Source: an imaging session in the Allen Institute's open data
# Inhibitory neurons in mouse visual cortex keep signalling a still picture for as long as it is shown

Visual neurons are known for responding to change and then adapting. In this mouse, many inhibitory neurons of primary visual cortex did something more. When a motionless pattern of stripes stayed on the screen, they settled within a few seconds into a level of activity specific to that pattern. As a group they kept it, without fading, through presentations lasting up to about a minute. They also told apart two gratings of the same orientation, and their surrounding axons and dendrites carried a faint map that probably reflects where the stripes lay.

This came to light partly because the mouse was impatient. It was early in training, and each premature lick postponed the next picture. The animal thus gave itself exposures far longer than those in most experiments on vision.

## The cells and the task

Inhibitory interneurons release GABA onto their neighbours and regulate how strongly the cortex responds. From other work, parvalbumin cells mainly inhibit cell bodies, somatostatin cells inhibit dendrites, and VIP cells inhibit other interneurons. Layer 1, roughly the top 100 µm, has its own types, including neurogliaform cells. Here the calcium indicator jGCaMP8s was targeted to all GABA neurons, so these classes are mixed and no cell's type is known.

The recording covers one hour in a five-month-old female mouse, head-fixed on a running wheel. Eight planes, each 400 µm across and 34 to 298 µm deep, were imaged about 11 times a second. They span roughly layers 1 to 3. They contained 475 cells, after setting aside 149 probable second images of the same cells. Activity is given as ΔF/F, the percentage by which fluorescence exceeds a cell's baseline, and differences are given in percentage points.

A stationary grating filled the screen without pause. It turned by a right angle 300 times, and a lick within a second of a turn earned water; 26 turns brought free water. Each picture lasted a median of 8.7 s and at most 69 s. There were four pictures, labelled 0°, 90°, 180° and 270°. The published protocol centres a black-white edge on the screen (Groblewski et al., 2020). The 0° and 180° gratings should therefore be twins, with the same stripes but black and white exchanged, and so should 90° and 270°.

## A lasting signal, sensitive to where the stripes fall

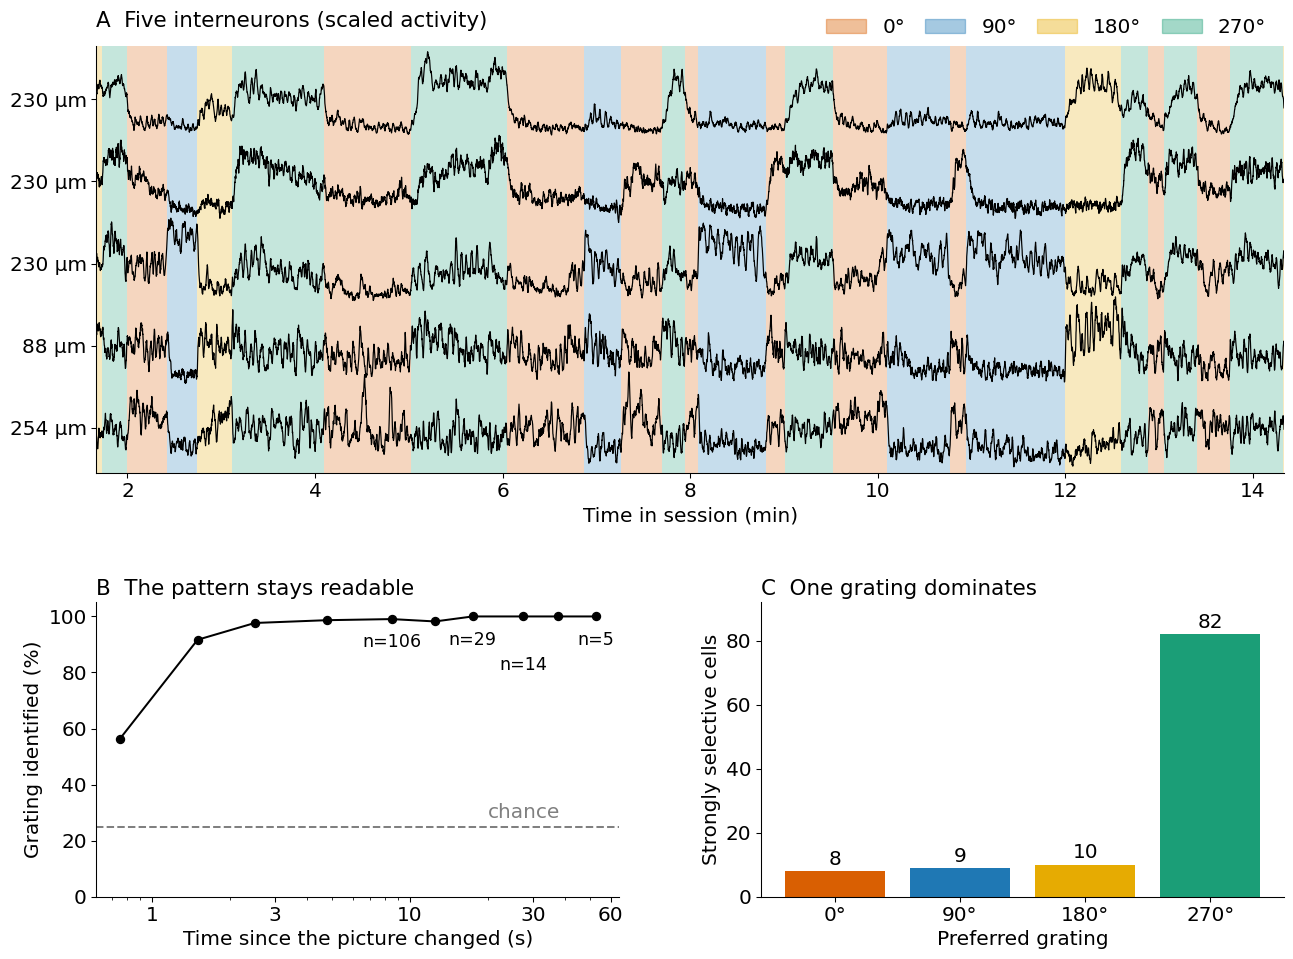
**Interneurons keep reporting an unchanging picture.** The example cells in panel A, chosen for their clarity, step up or down at a change and mostly stay near the new level until the next. Between 3 and 6.5 s after a change, 87% of all cells still depended measurably on which grating was showing. For many the effect was small. But 109 cells (23%) were strongly selective, meaning that the grating explained over a fifth of their variation between presentations once movement, licking and slow drift were allowed for. Their best and worst gratings differed by a median of 30 points.

Together the cells identified the grating in 296 of 300 presentations when tested on held-out trials, against one in four by chance. The settled pattern took a second or two to replace the previous one (panel B), and then it lasted. It gave the right answer in all 14 presentations still showing at 25 to 30 s, and in all five at 50 to 55 s. In those 14 presentations it had 93% of its usual strength in the first few seconds and 99% at 20 to 30 s.

The signal was stable across the hour: the pattern from the first hundred presentations identified 95% of the last hundred. Running and licking did not explain it, since they identified the grating only 24% of the time. Stray screen light is also unlikely. Cells in the same plane had opposite preferences, and accuracy stayed at 99% without the background glow around each cell or the average shared by all cells.

The simplest mechanism is continuing drive from the eye, relayed through the thalamus and local excitatory cells. Small eye movements may keep refreshing that drive, and they were not measured here. Nothing in the result requires memory, because the picture was always present.

**Twin gratings are different pictures to these cells.** A cell that cared only about orientation would treat the twins alike. Yet 329 cells distinguished 90° from 270°, and 172 distinguished 0° from 180°. For half of the strongly selective cells (54 of 109), the worst grating was the twin of the best. Averaged over the population, twins were about as distinct as gratings at right angles.

The preferences were also lopsided. Of the 109 strongly selective cells, 82 preferred 270°, while each other grating claimed ten or fewer (panel C). With the mouse at rest, the whole population averaged 17% ΔF/F during that grating and 7 to 8% during the others. The bias was present in both halves of the hour and during running. All four gratings earned the same reward, so value is an unlikely cause.

A probable explanation is geometric. This small patch of cortex views a small patch of screen, and a given grating may cover most of it with one dark or one bright stripe. Many interneurons are known to pool input from nearby excitatory cells. Such pooling would average away orientation preferences, which are intermingled in the mouse, but would preserve anything the neighbours have in common, such as the local stripe. Receptive fields were not mapped, so which shade the cells favoured is unknown. A difference in overall brightness or pupil size between gratings could also contribute.

## A faint imprint of the stripes

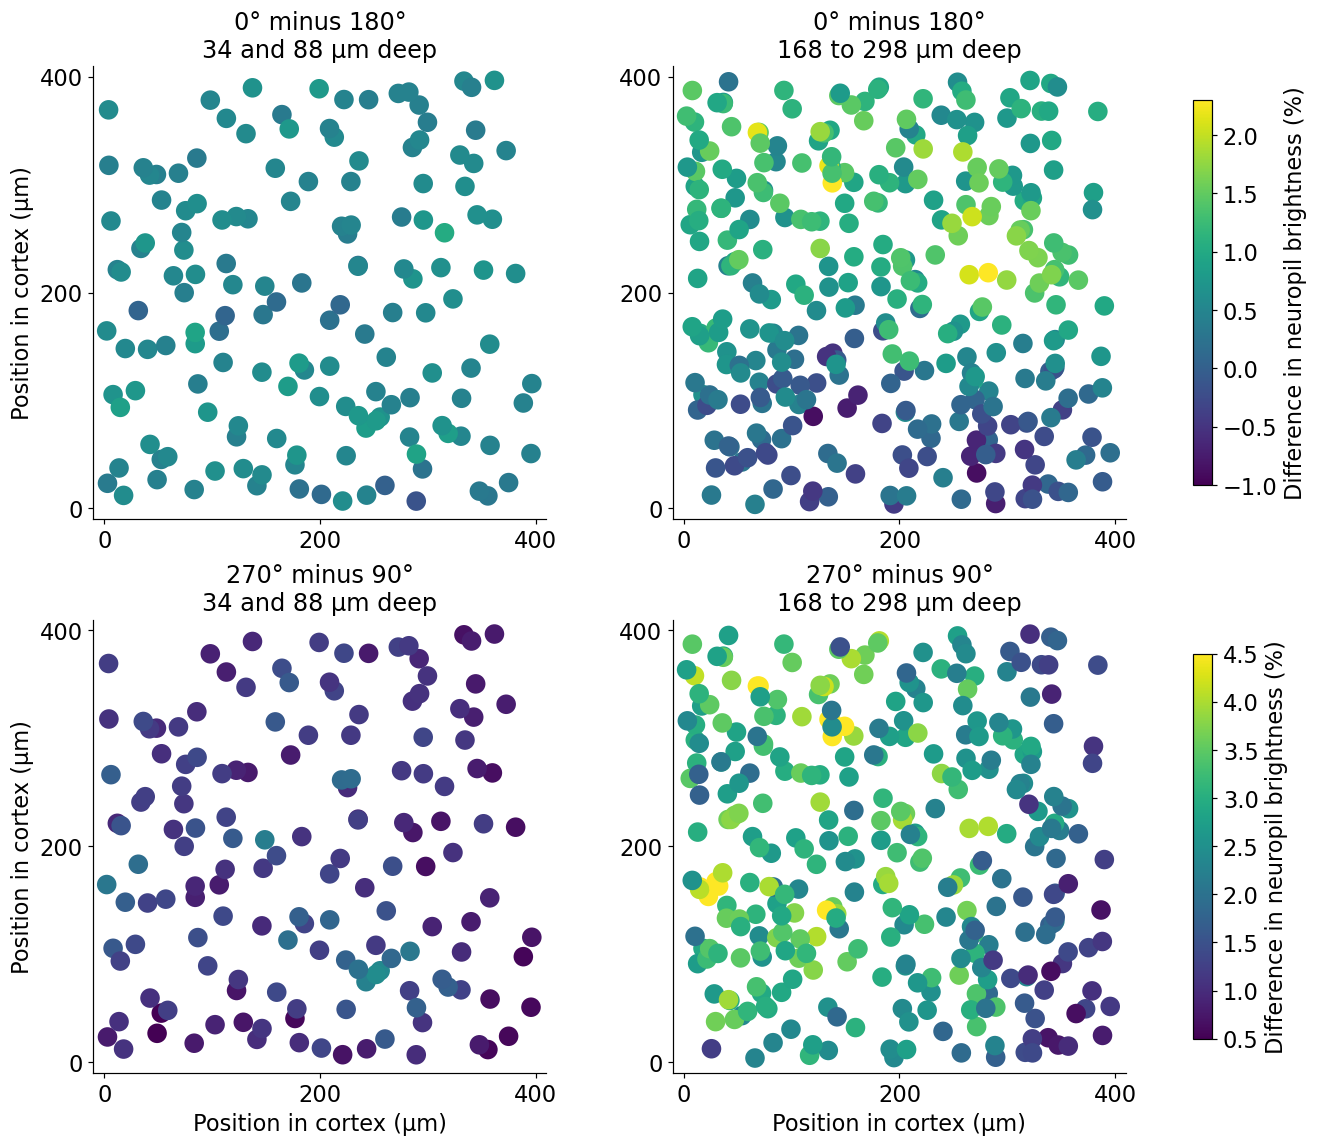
**The inhibitory meshwork carries two maps, nearly at right angles.** The geometric explanation makes a prediction. Neighbouring points in visual cortex view neighbouring points in space. The preference for one twin over the other should therefore shift across the tissue, and it should shift in a different direction for the perpendicular pair.

The neuropil, the mesh of inhibitory axons and dendrites between cell bodies, behaved this way. Each dot in the figure is the neuropil around one cell. At depths of 168 to 298 µm, the difference between 0° and 180° changed along one axis of the cortex and reversed sign. The difference between 270° and 90° changed along an axis 78° away, without reversing. Both gradients were small, just under 2% of mean brightness across 400 µm, but they exceeded all of 1,000 shuffles of the twins' labels. Each appeared in all four deep planes, and the maps from the two halves of the session agreed, with correlations of about 0.8.

The gradients were weak or absent at 34 and 88 µm. They survived allowance for how responsive each spot was in general, and they formed within about 0.3 s of a change, which argues against slower changes in blood flow. Two results call for caution. The 270° gradient was only about half as steep when the mouse was at rest. And cell bodies followed the maps only loosely: their gradients pointed the same ways, but position explained just 4% of the differences among deep cells, compared with 34 to 66% in the neuropil. A plausible reading is that each interneuron has its own idiosyncratic view of the stripes, and that the orderly map emerges where the branches of many cells overlap.

## Depth, running and the end of the picture

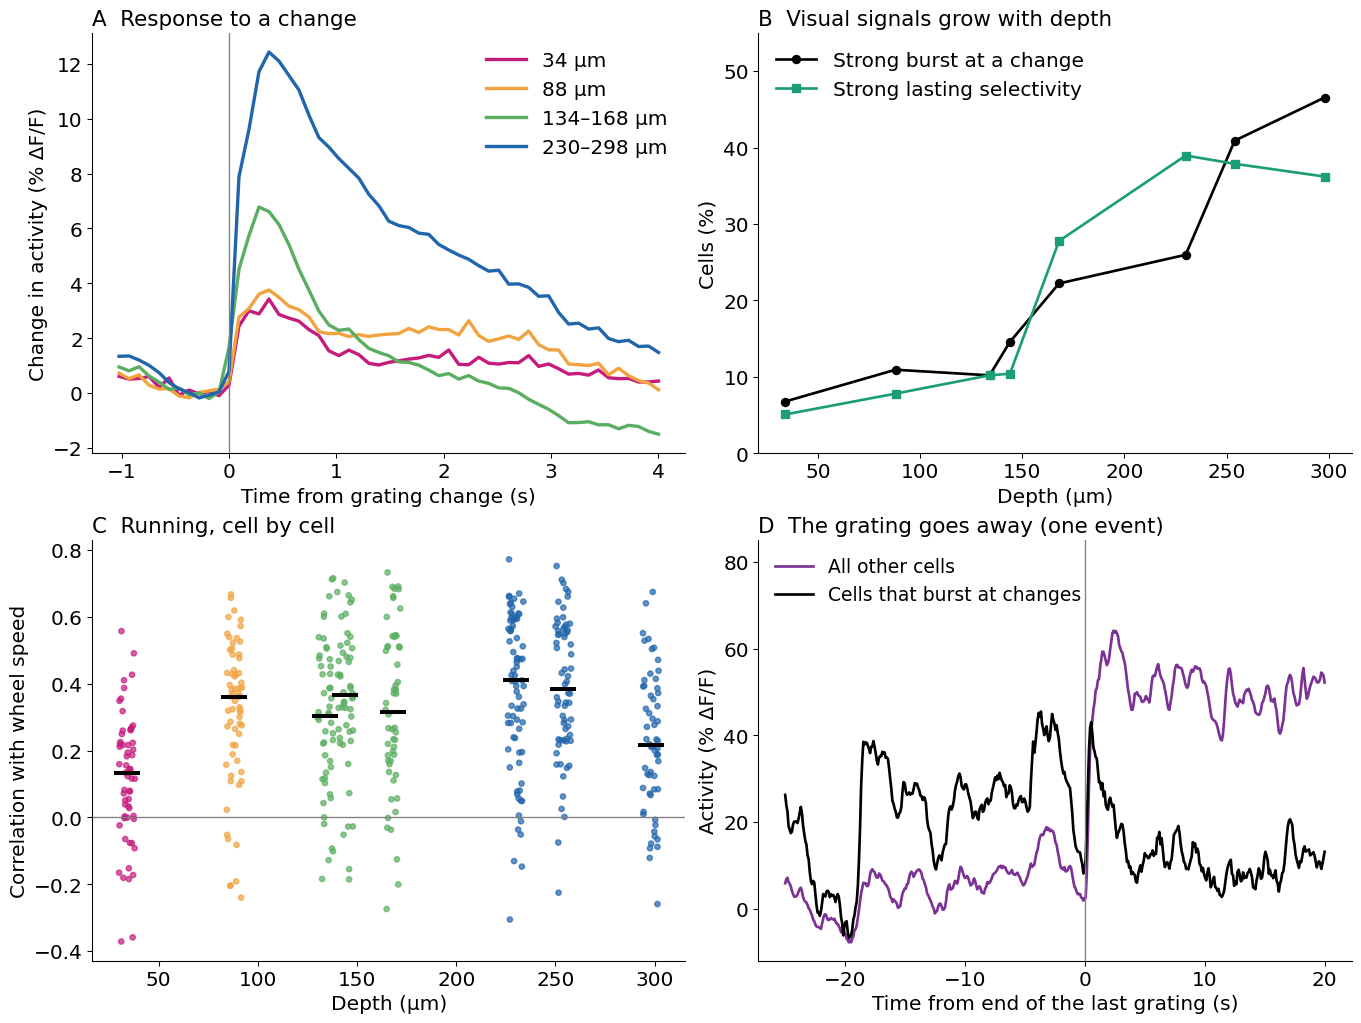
**Vision grows stronger with depth, and depth matters more than sideways distance.** Each change also set off a brief burst, beginning within a tenth of a second and peaking near 0.4 s (panel A). It raised activity in 71% of cells and lowered it in 9%, or 53% and 21% with the surrounding glow subtracted in full. Sham changes, when the picture stayed the same, produced no burst. The burst exceeded 10 points in 109 cells, of which all but one rose for all four gratings. This count matches that of the strongly selective cells by coincidence, and only 39 cells belonged to both groups. Announcing a change and holding the picture are thus partly separate jobs.

Both were concentrated in the deeper planes (panel B). Strong bursts occurred in 7% of cells at 34 µm, in layer 1, and in 37% at 230 to 298 µm. Strong lasting selectivity rose from 5% to 38%. Among the cleanest half of the cells, the trend in selectivity held (9% to 46%), while the trend in bursts was weaker (14% to 25%). The deep cells lie nearer the input arriving from layer 4 and should include more parvalbumin and somatostatin cells. Either fact could explain the gradient.

Moment-to-moment activity showed a similar layering. Two cells in one plane had a correlation of about 0.30 when 20 to 50 µm apart, and still 0.28 when more than 300 µm apart. Cells separated by 180 µm or more in depth averaged only 0.17, partly because the deepest cells were weakly coupled even to each other (0.16). But cells at 34 µm correlated with each other at 0.26 and cells at 230 µm with each other at 0.30, while across the two groups the figure was 0.15. Beneath the shared fluctuations lay only a small local excess, about 0.05 between close neighbours. This suggests that broad inputs reach the whole width of the patch but act differently on different layers.

**Running lifts most cells, but least at the surface.** Activity rose with wheel speed in 79% of cells and fell in 6% (panel C). Individual cells kept their tendencies between the two halves of the hour, with a correlation of 0.73. From 88 to 254 µm, sustained running added a median of 22 points. At 34 µm it added only 4, and even that little may owe something to the surrounding neuropil. The effect was already large at 88 µm, near the base of layer 1 (about 16 points), and it weakened again in the deepest plane (9 points).

Running raised the floor more than it sharpened the picture. In the strongly selective cells, activity during the worst grating went from 2% ΔF/F at rest to 26% in running. During the best grating it went from 29% to 62%. The gap between them widened by about 30%, and the pattern seen at rest or in slow movement still identified 92% of gratings during running. The first quarter second of the burst did not grow at all, measuring 19 points in both states.

Widespread excitation agrees with earlier findings that running recruits VIP, somatostatin and parvalbumin cells alike during visual stimulation (Pakan et al., 2016). Acetylcholine and movement-related input from other areas are likely sources. The weak effect at the surface is less expected, since the class that dominates layer 1 is on average excited by running. Its subtypes differ, however, and some are most active in quiet states (Bugeon et al., 2022).

**Removing the picture switched on most cells.** When the task ended, the average interneuron jumped from 11% to 42% ΔF/F within about half a second. It stayed near there for the remaining 20 s (panel D). That is as high as during sustained running, which averaged 37%, yet the wheel barely moved. The cells that burst at changes were split: after one last transient about half fell, and the group's average dropped from 21% in the preceding minute to 12%, near its usual resting level. All the others together rose from 9% to 51%.

High-contrast moving gratings are known to suppress VIP cells (Millman et al., 2020), so part of the surge may be a release from suppression. But the cells that held the 270° picture did not fall silent; they too rose, from 20% to 50%. Of the nine earlier episodes that most resembled the surge, eight came during that grating. One guess is that the 270° grating and the empty screen look alike to this patch of cortex, perhaps in local brightness. The ending was a single event, however. What the screen then showed is unverified, and surprise could produce something similar.

## What the cells do when the mouse acts

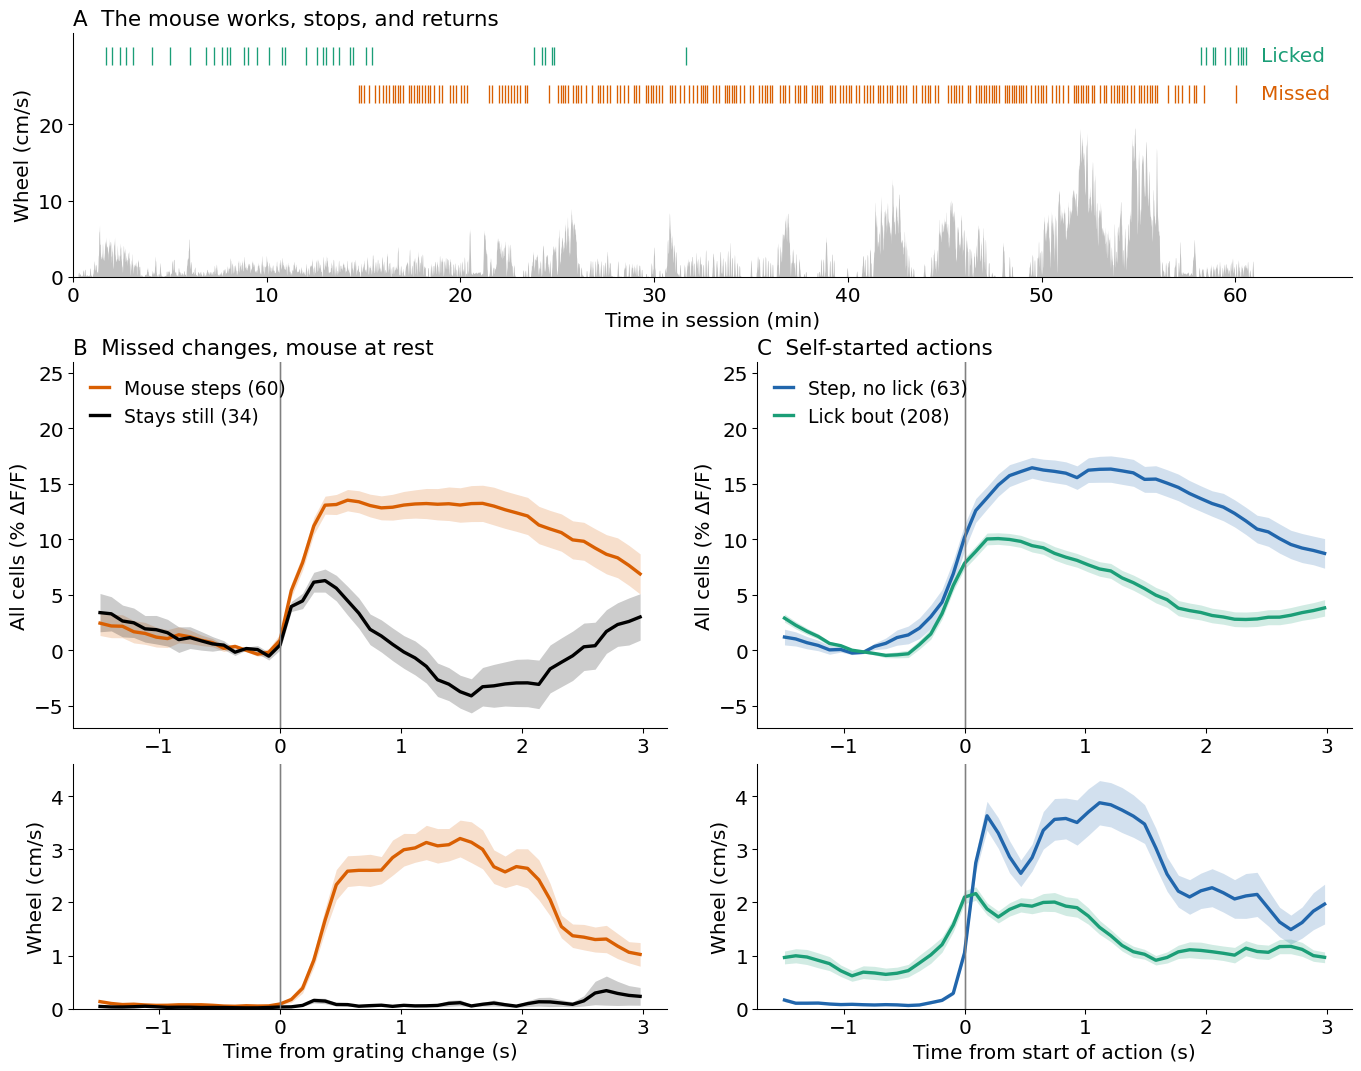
The mouse licked for all of its first 27 test changes, with a median delay of 0.36 s. It also licked so freely then that about two thirds would have been caught by chance, although its timing was far tighter than guessing would give. After 15 minutes it largely stopped, answering 8 of the next 235, and in the last few minutes it returned to answer 10 of 12 (panel A).

**The circuit still registers missed changes, and often so does the mouse.** The lasting pattern identified the grating after all 45 hits and after 225 of 229 misses. In the strongly bursting cells, the first quarter second of the response was only slightly larger on hits, 21 against 18 points. That edge came from the early part of the session, when changes were rarer, and the 16 later hits averaged 17 points. The collapse in performance therefore did not come from a loss of the visual signal in these cells.

The mouse's feet support this. On 94 misses it was standing still beforehand and made no lick. On 60 of these (64%) it began to step, a median of 0.31 s after the change. At comparable moments without a change it stepped 16% of the time. Many misses were evidently changes that the animal detected but did not lick for, perhaps because it was no longer thirsty enough.

Those steps reshaped the apparent visual response (panel B). When the mouse stepped, the population was still 13 points above its starting level 1 to 2 s later. When it stayed still, the burst was over in about a second and activity dipped to 3 points below. Much of the slow tail of the average response thus goes with movement. In the strongly bursting cells, the early response was also larger before a step, 20 against 16 points. It may help trigger the step, or it may already contain the first of the movement signal.

**Interneurons rise together as the mouse starts to move.** Away from any change, the mouse made 63 steps from rest without licking. In all, 419 cells rose and only 4 fell. Even 20 of the 27 cells that were quieter during running rose at the start of a step, so starting to move and continuing to move affect them in opposite ways. Population activity reached a fifth of its peak about 0.26 s before the wheel clearly moved (panel C). Measured from the wheel's first slight stirring, however, the lead shrank to 0.1 s or less, about one imaging frame.

The 208 self-started bouts of licking recruited much the same cells in the same proportions, with a correlation of 0.85 between the two patterns. Activity began to rise about 0.24 s before the first lick, but so did wheel speed. Since 203 of these bouts came with some wheel movement, they give no evidence for a separate licking signal. The rise looks like a general signal of body movement, probably from arousal systems or motor areas. Whether it truly comes first is unresolved, because shifts of posture or gaze were not measured.

## What this suggests about the circuit

In this one mouse, interneurons in visual cortex combined three signals: a brief announcement that the picture had changed, a broad rise accompanying movement, and a lasting pattern specific to the picture. The third is the least familiar. It suggests that excitatory cells here receive a standing pattern of inhibition that depends on the layout of the scene, even after half a minute of viewing.

Such inhibition could offset the steady input from an unchanging scene and leave excitatory cells ready to signal what is new. That is a guess, because excitatory cells were not recorded and calcium is an indirect measure of GABA release. The geometric account could be tested by sliding the stripes across the screen. If it is right, the maps should slide across the cortex with them, and the dominance of one grating should pass to its twin.

